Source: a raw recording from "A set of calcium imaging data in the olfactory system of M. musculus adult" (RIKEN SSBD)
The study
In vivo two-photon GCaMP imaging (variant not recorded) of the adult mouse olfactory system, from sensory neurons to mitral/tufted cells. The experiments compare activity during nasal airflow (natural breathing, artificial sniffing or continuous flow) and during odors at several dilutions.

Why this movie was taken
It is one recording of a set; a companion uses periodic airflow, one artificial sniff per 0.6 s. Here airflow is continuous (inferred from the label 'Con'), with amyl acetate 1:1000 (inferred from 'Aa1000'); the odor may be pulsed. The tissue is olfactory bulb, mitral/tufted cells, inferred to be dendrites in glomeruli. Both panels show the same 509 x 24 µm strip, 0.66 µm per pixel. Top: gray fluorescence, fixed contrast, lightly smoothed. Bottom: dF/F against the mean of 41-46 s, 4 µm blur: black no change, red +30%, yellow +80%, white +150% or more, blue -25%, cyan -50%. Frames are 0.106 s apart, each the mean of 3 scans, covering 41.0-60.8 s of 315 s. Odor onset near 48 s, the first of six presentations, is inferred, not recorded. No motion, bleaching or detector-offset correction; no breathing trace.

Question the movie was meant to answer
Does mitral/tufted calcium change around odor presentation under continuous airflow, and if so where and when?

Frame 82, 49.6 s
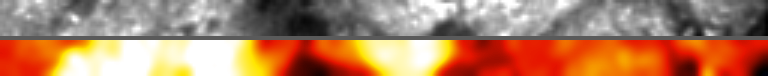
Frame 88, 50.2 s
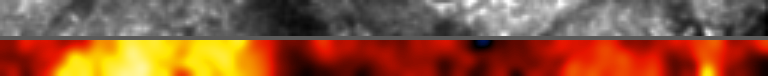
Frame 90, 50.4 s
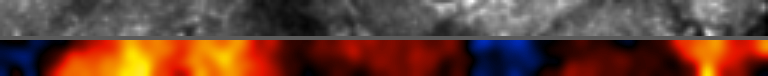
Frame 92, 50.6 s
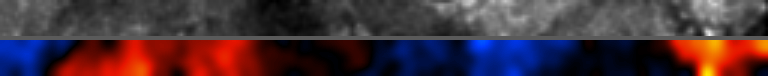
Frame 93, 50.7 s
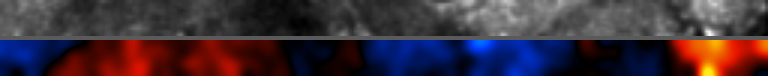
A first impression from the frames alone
Funnel-shaped active territory narrows onto one bright spot, possibly one cell and its tuft. Frames: from 49.6 s one side of a small profile brightens strongly while the other side stays nearly unchanged. In dF/F at 50.4-51.6 s the active zone is a funnel whose stem meets this spot, and spot and tuft fade together. Inference: the spot may be a primary dendrite or external tufted cell body feeding the tuft, so much of the sustained signal could come from one or a few cells rather than the whole glomerulus. The unequal brightening would suggest two adjacent profiles, only one of them active.

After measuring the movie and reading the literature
One bright spot follows a smell-responding glomerulus
In a mouse's smell centre, one spot about 6 micrometres wide lights up with the glomerulus (a round knot of nerve endings) beside it during one odor response in each of two recordings, and it may be one process or cell of that glomerulus, but no connection is shown and the spot itself holds only about 5 to 17% of the local signal.

The tests that would settle the reader's inference, a z-stack or sparse labelling, cannot be run on this strip. What can be said concerns one spot during one odor response in each of two recordings of apparently the same field.

The observation holds. Under the right-hand glomerulus, at the strip's edge, a spot about 6 µm wide brightens from frame 81-82, stays high until about frame 98 and fades by frame 107. Over frames 90-100 it rises +2.71 against a baseline SD of 0.107, while the adjoining half of the profile rises +0.40 and a second profile at the same edge +0.04. At rest the profile is brightest slightly to the right of where the rise centres, so two overlapping structures, one active, is a fair reading. With periodic airflow the spot returns, +1.88 against +0.36. Drift is small, and the unchanged neighbouring profile argues against a focus shift. Averaging three scans and light smoothing could blur borders and fast timing, but not create so local a rise.

The spot shares the glomerulus's activity. It correlates 0.95 with the tuft in both movies, against 0.28 and 0.24 with the left neighbour, and 0.93 and 0.90 after nearby haze is subtracted. This shows a shared territory, not a particular parent: the region to the right also reaches 0.89 and 0.88, and the airflow rhythm before the odor is shared by the haze.

Connection is untested. The funnel appears in dF/F without the blur, but largely because a dim gap is divided by its own dimness. In raw fluorescence change a trough separates spot from tuft in both movies, with a weak bridge. A dendrite dipping out of the plane, or two neighbours with scattered light, would both give that. The spot falls earlier by a median of three frames; the interval excludes zero in only one of two movies.

That one or a few cells supply much of the signal is not supported. The spot holds 8-17% and 5-12% of the local change, depending on the box, the tuft has several hot points, and patches of tuft predict the tuft as well as the spot does. An arbor extending beyond its stem would not be counted, so this is not a disproof.

I read it as one active process or cell body of this glomerulus among several (about 70%); compartment and type are inferred. That is ordinary: PMC6597857 (opened) shows sister tufted cells with differing timing beside their glomerular signal, and PMC3578271 shows responding cells hugging their glomerulus. The record has no paper, and the source was not found in the open collection.

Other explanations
1. Parent dendrite or soma of the visible tuft, carrying much of its signal (the reader's strong form): about 10%. For: weak bridge above both flanks; spot explains 91% and 90% of tuft variance. Against: tuft patches explain the rest of the tuft as well or better (0.869-0.935; 0.920-0.977); small share; earlier fade.
2. An element of another unit (deeper or neighbouring) with similar timing: about 17%. For: trough; fall earlier than the tuft by a median of 3 frames (0.3 s) in both (95% 1 to 5; 0 to 6, the second not clear of zero); a sniff-phase lag of about 16 degrees. Against: shared fast changes.
3. Motion, focus, edge or display artefact for the spot itself: under 3%. Small drift; the profile at the same edge is unchanged in both movies.
4. The funnel outline as a normalisation effect: largely true (dim gap, 28 counts against about 65 in the tuft). The blur only smooths it.

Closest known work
Nearest: PMC6597857 (opened). Sister superficial tufted cells of one glomerulus imaged with the glomerular signal (Fig. 7E-H by caption); onset, rise and duration differ among sisters. Same: cell-scale element beside its glomerular signal. Different: identified somata and inhalation-triggered averages. Nothing general is left as new; this is one unidentified spot under continuous and periodic airflow.
PMC3578271 (opened): about 80% of responding juxtaglomerular neurons lie within 20 µm of the glomerulus with the same odor specificity. Different: all cell types dye-loaded.
PMC6397951 (opened): juxtaglomerular cells putatively of one glomerulus share narrow onset latencies. Different: interneurons, faster sampling.
PMC5890244 (abstract in a check only): sister mitral/tufted cells respond diversely. Different: no stem and tuft imaged.

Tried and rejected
Spot-specific timecourse: the residual after fitting the tuft is autocorrelated (0.68, 0.59), but tuft patches reach 0.71 and 0.72. Earlier fade: the interval excludes zero in the main movie only, and two patches at the territory's edges match or precede the spot. Left-glomerulus contamination of the tuft: adding it raised R2 only from 0.910 to 0.911 and 0.897 to 0.902. Blur as the cause of the funnel: rejected; the unblurred ratio has it too. Sniff phase as proof of membership: rejected, since the haze shares it. In the periodic movie the spot clips in 10 frames, so its peaks there are understated.

